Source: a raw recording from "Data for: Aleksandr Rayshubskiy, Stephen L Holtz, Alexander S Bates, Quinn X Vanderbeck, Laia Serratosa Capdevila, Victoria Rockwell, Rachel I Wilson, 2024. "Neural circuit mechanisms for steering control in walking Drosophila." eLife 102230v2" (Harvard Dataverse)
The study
The paper concerns neural circuits for steering in walking Drosophila. This part of the deposit holds 177 two-photon trials of the central complex, from four experimental and four control flies. File names suggest that pump puffs (presumably ATP) were meant to activate P-EN1 neurons through the channel P2X2 while calcium was imaged in E-PG compass neurons; controls lack the P-EN1 driver. All of this is inferred.

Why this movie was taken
It is one trial among many (experimental fly 23, trial 23), not chosen for what it shows, and may be uneventful. The fly is alive, inferred to be tethered on a ball; walking is not shown. Top: green is channel 1 (inferred GCaMP6f in E-PG neurons), magenta the red detector (source unknown). Bottom: green dF/F of the same field, black-red-yellow-white for 0 to 1.0, relative to each pixel's 20th percentile. There are 250 frames, 0.2421 s each, covering 0 to 60.5 s. One inferred puff is logged at 43.6 s; substance, dose and site are unrecorded. Each frame averages 3 volumes of 16 planes, so depths overlap. Smoothed, no motion correction: brain movement can also change dF/F. Neuropil, orientation and scale are not given.

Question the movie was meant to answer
Does the green signal change during the trial, where and when, and is any change related in time to the logged puff?

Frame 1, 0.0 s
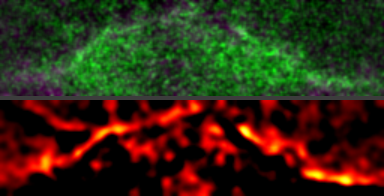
The E-PG neurons are the fly's compass cells. In other work, their dendrites tile the ring-like ellipsoid body, and their axons carry the same heading signal to the protocerebral bridge and gall. Recurrent excitation and broad inhibition confine activity to a "bump" in the ellipsoid body, with matching peaks in the bridge. P-EN1 neurons take input in the bridge and project back to the ellipsoid body shifted by about one sector, so when the fly turns, unequal left and right P-EN1 activity pushes the bump around. The puff logged at 43.6 s presumably delivers ATP to open P2X2 in P-EN1 cells, testing whether driving them displaces the E-PG bump.

The puff is still far off, so this is spontaneous state. GCaMP, presumably in E-PG processes, fills an arched neuropil diffusely on both sides of a dimmer middle, and no compact bump stands out. The strongest dF/F instead forms thin ridges along the arch's upper border and out along its flanks, with only weak patches inside. A bump should occupy a sector of neuropil rather than trace its edge, so the brain probably sits slightly displaced from its usual position here. Real calcium activity at the border cannot be excluded from one frame.

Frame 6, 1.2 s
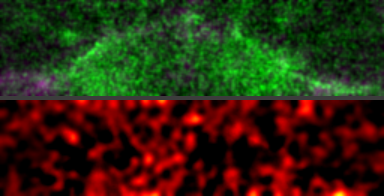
The brain probably settled back toward its usual resting position, while the E-PG population showed no clear change in activity. The border ridges persisted to about 0.7 s, weakened by 1.0 s and are gone now, leaving scattered dF/F with no preferred sector. They faded together on both flanks, while the GCaMP-filled arch and its lateral process came to lie slightly lower, by similar amounts. That strengthens the displacement reading: a shared shift moves every edge at once, whereas a moving bump should dim one sector and brighten another. GCaMP6f can decay within this time, so a real border signal is not fully excluded. In other tethered-fly preparations, muscle contractions shift the brain this way; the cause here is unseen.

Both sides of the neuropil still fluoresce diffusely. That does not mean the compass is silent: a bump parked in one sector would largely be absorbed into that sector's own baseline, and overlapping depths could blur it further.

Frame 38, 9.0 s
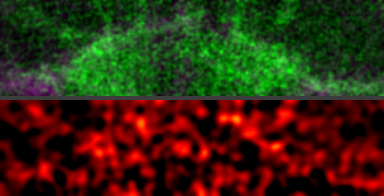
The E-PG processes on the side of the arch away from the red-rich tissue were probably mildly active from about 1.5 to 4 s, then quiet. Their interior GCaMP, allowing for brain movement, stays about 0.1 to 0.15 dF/F above rest over these frames, with a visible connected patch at 1.7 to 1.9 s, and returns to baseline by about 4.6 s. The other side shows little change, and the brain sits near its usual position, so calcium explains this better than displacement. It fits a weak compass bump in these sectors, though no travel is resolved.

After that, dF/F is scattered, and patches such as one near the midline at 3.9 s are absent from neighbouring frames, so most are probably photon noise.

A thin ridge at 7.8 s along one flank, with weaker traces along the opposite flank and the lateral process, follows edges like the opening ridges. A small, brief brain movement probably recurred. A bump that stays put, or is too weak for this signal, remains possible from 5 to 9 s.

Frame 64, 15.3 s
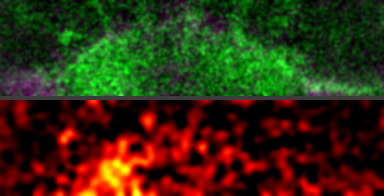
E-PG processes on one side of the arch have probably become more active. Up to 14.3 s the sampled frames show only scattered flicker. By 15.3 s a broad, connected rise fills the interior of the side next to the tissue strong in the red detector, peaking around 0.7 to 0.9 dF/F, and raw GCaMP brightens there too. The opposite side and the lateral process show no comparable rise.

Unlike the earlier ridges, this rise occupies neuropil rather than tracing edges, so a sideways shift explains it poorly. A tilt or depth change affecting one side remains possible.

A compass bump strengthening or arriving in these sectors would fit, perhaps with a turn or renewed walking, but behaviour is unseen. No travel through neighbouring sectors is resolved. A bridge bump should have a matching peak on the other side; none appears, which weakly favours the ellipsoid body. The puff is 28 s away, so this change is spontaneous with respect to it.

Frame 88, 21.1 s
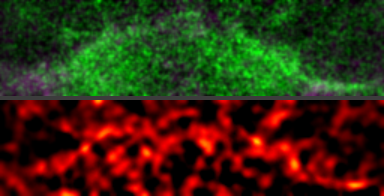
The E-PG processes that became active on one side of the arch quieten slowly, and the activity probably slips toward the lower midline as they do. Inner-part dF/F falls from about 0.4 to 0.25 within a frame of its 15.3 s peak, then holds near 0.25 until 17.3 s and drops to about 0.1 by 19 s. That plateau outlasts GCaMP6f decay, so firing probably tapered off rather than stopping at once. Between 17.3 and 18.2 s the neighbouring neuropil at the lower midline rises to about 0.2 to 0.4, as the side itself fades, then weakens.

A rise that leaves one sector and appears in the next is what a drifting compass bump should do. The step is small and close to the crop, so a broad bump that simply weakened from its outer edge is also possible. The opposite side shows no comparable rise. The arch barely moves, so a sideways shift explains this poorly. A faint residue, about 0.1, remains in the 15.3 s side.

At 21.1 s, thin ridges trace both flanks and the lateral process, which sits slightly higher. The brain has probably shifted again, so this is weak evidence for new E-PG activity.

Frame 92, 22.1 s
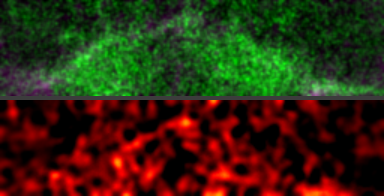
The brain probably moved back and forth within this second, with no clear change in E-PG activity. At 21.4 s dF/F rises together along both flanks of the arch, at its apex and along the lateral process, then mostly collapses by 21.6 s. A weaker ridge returns on one flank at 21.9 s. The lateral process gives the best evidence: it starts high and ends lower, and its dF/F moves with it, leaving the upper track dark and appearing along the lower border at 22.1 s. One labelled structure crossing fixed pixels explains this better than separate neurons firing.

The flank patch at 21.4 s is broader than a ridge and reaches into neuropil on the side that stayed quiet at 15.3 s, so a brief calcium rise there remains possible. Its near-loss in one 0.24 s frame is fast for GCaMP6f, however, and nothing connected follows in adjoining sectors. No travelling bump is resolved, and the puff is still over 21 s away.

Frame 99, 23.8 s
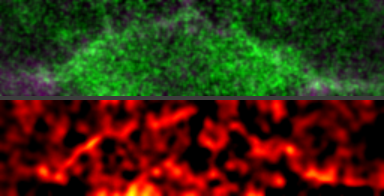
The E-PG processes at the lower midline have probably become mildly active again, and the brain shifts upward at the end of the interval. From 22.4 to 23.8 s the neuropil there and just toward the 15.3 s side stays about 0.2 to 0.4 above rest in every frame, after allowing for brain movement. For most of that time the arch lies within its usual jitter, so labelled tissue sliding into view explains this poorly. This is where activity went as the 15.3 s rise faded, so a weak compass bump may be sitting here or just below the crop. It is much fainter than the 15.3 s rise, and the crop hides whatever lies below.

A thin ridge crosses the arch's top at 23.6 s, and by 23.8 s ridges follow both flanks and the lateral process, which sits slightly higher than at 22.1 s. Edges on both sides changing together again favour displacement over a travelling bump. The puff is still about 20 s away.

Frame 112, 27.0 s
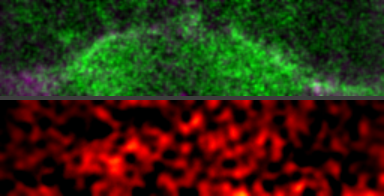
The E-PG processes at the lower midline and in the adjoining 15.3 s side probably stay mildly active, while the brain makes its largest excursion since the opening second and settles back. At 24.3 s dF/F rises sharply and together along both flanks of the arch, the lateral process and a faint labelled strand outside one flank. These edges weaken by 24.8 s and are lost by 25.3 s. A dark band lies just beneath the raised lateral process, which later sits lower, as expected if one labelled structure moved up and back.

After allowing for that movement, GCaMP at the lower midline remains about 0.2 above rest from 24 to 27 s, and the 15.3 s side about 0.1. Both lasted through the displacement and its return, so movement does not explain them. At 25.8 s patches inside that side make it visible, but from frame to frame it is close to the flicker. A weak, broad bump held near the midline and this side would fit. This is over 16 s before the puff, so it is spontaneous with respect to it.

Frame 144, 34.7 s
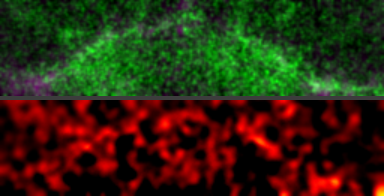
The E-PG population falls to its resting level by about 27.5 s and stays there, with no sustained rise before the puff, which is still about 9 s away at the end. The mild signal at the lower midline drops from about 0.2 to near baseline just after 27 s, and the 15.3 s side follows, with raw GCaMP there slightly dimmer by 34.7 s. The weak activity that had lingered since 15.3 s has therefore probably ended, or its bump has left through the hidden lower neuropil. Small bright spots at the lower crop, on one side at 30.9 s and the other at 32.1 s, do not persist or spread into neighbouring neuropil, so they do not trace a moving bump.

By 34.7 s a thin dF/F ridge lies on the flank nearest the lateral process, with patches at that process's root and far end, while the interior beneath the flank is dark. This edge pattern probably reflects another small brain shift. The opposite flank shows no clear ridge, however, so local calcium activity remains possible.

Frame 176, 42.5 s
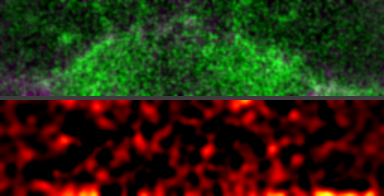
The E-PG population stays near rest up to the last second before the puff, while the brain makes small, brief downward dips. The flank ridge at 34.7 s is gone by 36.0 s. A patch near the midline at 36.0 s and spots at 39.8 s are absent from neighbouring frames, so none behaves like a lasting or travelling compass bump. Raw GCaMP fills both sides of the arch without a steady shift in balance, and all the interior neuropil is at its lowest level of the trial so far. This is a clean baseline for the puff.

The patterned changes come late and do not last. At 41.3 s dF/F rises along the lower border of the lateral process, then fades within a frame. At 42.5 s it returns there and appears at the lower crop beneath both sides of the arch, while much of the upper flanks is dark. Two separate, frame-long downward shifts explain this better than separate E-PG neurons firing, although activity just below the crop cannot be excluded. Both precede the logged puff by more than a second.

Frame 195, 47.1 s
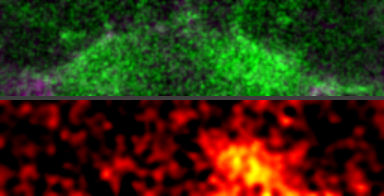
The E-PG processes at the lower midline switch on abruptly just after the puff, and the side opposite the 15.3 s event follows about three seconds later. At 43.7 s the lower midline is still at rest. At 44.0 s, within half a second of the 43.6 s puff, dF/F there and in the adjoining inner part of the 15.3 s side jumps to about 0.7, and it reaches about 0.9 at 44.5 s. It is the steepest rise seen so far. It lasts until 45.4 s and is largely gone at 45.7 s. The opposite interior then rises weakly from 46.2 s and strongly by 47.1 s, with raw GCaMP brightening. A faint patch at 43.2 s is gone in the next frames, so it does not show the response starting early.

This timing is what ATP-gated P2X2 driving P-EN1 cells, which excite E-PG neurons, should produce. The later rise could be the same bump pushed round through sectors below the crop, or a jump. One puff cannot prove the cause, however. The brain also jerks sharply downward at 43.5 s and is nearly back by 43.7 s. That cannot make a rise lasting over a second, but the fly may have moved or turned then, and a turn also shifts the bump.

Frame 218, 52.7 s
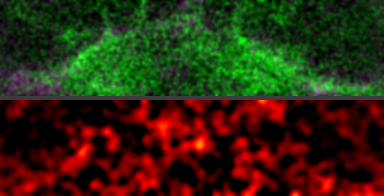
The E-PG processes on the side opposite the 15.3 s event hold the strongest activity on either flank so far, but its strength waxes and wanes. Averaged over that interior, dF/F reaches about 0.4 at 47.4 s, halves at 47.6 s, peaks near 0.55 at 47.9 s (about 1.0 at its brightest), and sinks to 0.15 at 48.4 to 48.6 s. It then holds near 0.4 from 48.8 to 49.6 s. The active spot barely moves between these pulses, and the arch and the other side stay steady, so the bump probably stayed in the same sectors while its amplitude fluctuated. The dips are quicker than the 0.63 s GCaMP6f off-constant used in other compass recordings (PMC5440168), so a small depth shift or a brief slip below the crop may contribute.

The rise falls to about 0.2 by 50.1 s, keeps that level in the same interior to about 51.3 s and breaks into scattered flicker by 52.7 s. No comparable rise follows in visible neighbouring neuropil, so the bump probably weakened or left through the crop. A ridge along the other flank at 50.1 s suggests a small brain shift instead.

This peak comes about 4.3 s after the puff. It is therefore more likely a later stage of what began at the lower midline, or a separate spontaneous shift, than a direct response.

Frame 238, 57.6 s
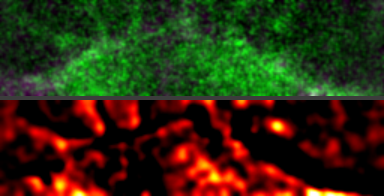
The E-PG population stays near rest from 52.7 to 56.9 s. The brain then probably moves sharply by 57.6 s, downward and toward the side active at 15.3 s. Until then dF/F is scattered, and weak patches near the midline change place and shape between sampled frames without forming a stable bump. By 57.6 s dF/F is near its maximum along the lower lateral process, with a dark band above it, and the process and the strands outside the arch have shifted together.

The broad rise in the inner part of the side active at 48.1 s looks more like calcium, but the same shift probably explains much of it. Brighter neuropil has slid into the dim middle, while the opposite inner edge darkens and its outer flank brightens. Added E-PG activity cannot be excluded. Coming about 14 s after the puff, this does not support a delayed P-EN1 effect, and the 47 to 49 s rise has not visibly resumed.

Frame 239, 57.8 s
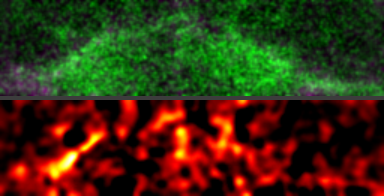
The brain has probably rebounded upward within one 0.24 s frame while staying displaced toward the side active at 15.3 s; no clear E-PG response accompanies it. The lateral process sits higher again, and its near-maximal dF/F has dropped to weak patches. A thin, near-maximal ridge now follows the outer flank of the 15.3 s side, where the GCaMP-filled edge has moved outward. The opposite flank has no matching ridge and is dark along part of its outer edge, as a remaining sideways offset would predict. Local calcium on the ridged flank is possible, but its interior stays only weakly raised, unlike the broad fill at 15.3 s.

The rise in the inner part of the side active at 48.1 s has weakened and broken up, leaving a streak near the midline. So large a loss in one frame is fast for GCaMP6f, which strengthens the displacement reading of that rise. Nothing here revives a puff-linked bump.

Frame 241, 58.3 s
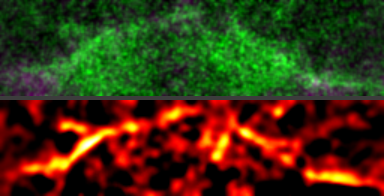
The brain has probably continued its rebound and overshot upward, holding there for at least two frames, with no clear change in E-PG activity. By 58.1 s near-maximal or strong dF/F lines both flanks of the arch, its apex, the lateral process and the strand outside the flank nearest the red-rich tissue, and this pattern persists at 58.3 s. The flank that lacked a ridge at 57.8 s now has one, so the sideways offset has probably shrunk while the upward shift grew. The lateral process lies slightly higher, with darkness beneath it. Separate E-PG neurons would have to fire together along nearly every upper edge to mimic this, and a compass bump should not.

Inside both sides, dF/F stays weak and patchy. The exception is a bright streak in the inner part of the side active at 48.1 s, but it changes shape and position between frames, so it may be an inner edge displaced with the brain; brief local calcium cannot be excluded. The puff-linked question is unchanged.

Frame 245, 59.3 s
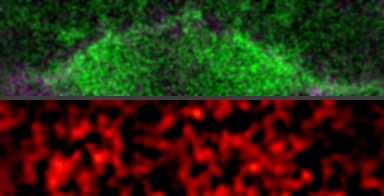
The brain has probably settled back to its usual position, leaving the E-PG population near rest with no visible compass bump. The edge ridges are still strong at 58.6 s, then drop sharply together by 58.8 s on the opposite flank, the arch's apex and the lateral process. A thin ridge along the flank of the side active at 15.3 s, with a weak trace on the lateral process, lingers to 59.0 s and is gone by 59.3 s, as the process comes to lie lower. The uneven finish suggests a small sideways or tilting offset that cleared last.

The streak inside the side active at 48.1 s joins that flank's ridge at 58.6 s and disappears with it by 58.8 s. This strengthens the view that it was a displaced edge, not local calcium.

At 59.3 s a weak patch lies low on the outer part of the 15.3 s side, but it barely exceeds the surrounding flicker. Almost 16 s after the puff, the 47 to 49 s rise has not resumed.

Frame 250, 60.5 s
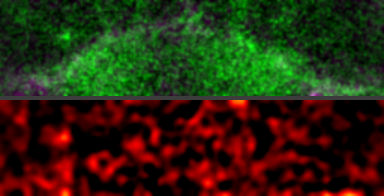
The E-PG population ends the trial near rest, with no compass bump visible. The weak patch low on the 15.3 s side is gone by 59.5 s, so it was probably noise. Spots near the midline at 59.5 and 59.8 s change place from frame to frame, and raw GCaMP shows no lasting change in balance between the sides.

The brain probably sinks slightly further. High dF/F recurs along the lower crop beneath the lateral process and its root, and the process lies a little lower by 60.5 s. This resembles the downward dip at 42.5 s, although local calcium there cannot be excluded.

Over the whole trial, E-PG activity probably rose in three episodes: weakly on one side at 1.5 to 4 s; on the other from 15.3 s, lingering faintly near the midline to 27 s; and, after 17 quiet seconds, from 44.0 to about 51 s. The last began within half a second of the puff with the steepest rise of the trial, which makes P-EN1 drive a good candidate. The earlier episodes show that activity also rises without a puff, so one trial cannot settle it; repeated puffs and driverless controls would.

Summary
E-PG neurons are the fly's compass cells. In other work, recurrent excitation and broad inhibition hold their activity in one bump, which P-EN1 input shifts as the fly turns (PMC5440168). Here GCaMP, presumably in E-PG processes, filled both sides of an arched neuropil, and activity was near rest for much of the minute.

Three episodes probably reflect calcium. From 1.5 to 4 s, one side rose weakly. At 15.3 s the other side brightened broadly, then faded as the lower midline rose at 17.3 to 18.2 s; a faint signal lingered there until about 27 s. After 17 quiet seconds, the lower midline jumped to about 0.7 dF/F at 44.0 s and 0.9 at 44.5 s, and was mostly gone by 45.7 s. The side opposite the 15.3 s event rose from 46.2 s, pulsed strongly between 47.1 and 49.8 s, and faded by about 52 s. This resembles a bump that appeared, relocated and then weakened or left view.

Most other patterned dF/F traced edges (0 to 1.0, 21 to 25, 43.5 and 57.6 to 59.0 s), so it probably came from brain movement.

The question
Yes, the green signal changes, and its steepest change follows the puff. The lower midline was still at rest at 43.7 s and strongly raised at 44.0 s, within half a second of the 43.6 s puff. The opposite side's phase peaked 4.3 s after it, so it is less directly tied. In two trials from other experimental flies, all six puffs were likewise followed by a rise within about a second. In two trials of one control fly, the bump recurred repeatedly and rises followed only some of 17 puffs; timing was weakly linked to puffs in one trial and not in the other. A P-EN1 effect is therefore likely but not proven: there is only one puff here, activity also rose without one, and the brain jerked at 43.5 s. Edge changes, including 57.6 s, should not be counted as responses.

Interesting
First, the post-puff rise appeared at the lower midline, and activity rose on the opposite side only after it was lost there. P-EN1 drive may have recruited one set of sectors, with the bump then jumping or travelling through hidden ones. Confidence is moderate for the first step and low for the second. Imaging the whole ring faster, with repeated puffs, sham puffs and driverless controls, would test this.

Second, between 47.1 and 49.8 s activity pulsed three times in nearly the same place, with dips at 47.6 and 48.4 to 48.6 s. Bump strength may therefore vary separately from position, perhaps with walking. Confidence is moderate to low, because the dips are quick for GCaMP6f and the crop hides the lower neuropil. Ball rotation recorded alongside would test it.

Third, the brain jerked down and back at 43.5 s, just before the response, and again at 57.6 s, then overshot upward. Muscle contractions linked to feeding movements, gut activity or struggling could cause this, and a startle or turn at 43.5 s could itself shift the bump. I am fairly confident of movement, but not of its cause. Filming the proboscis and legs, with registration to a stable marker, would test it.

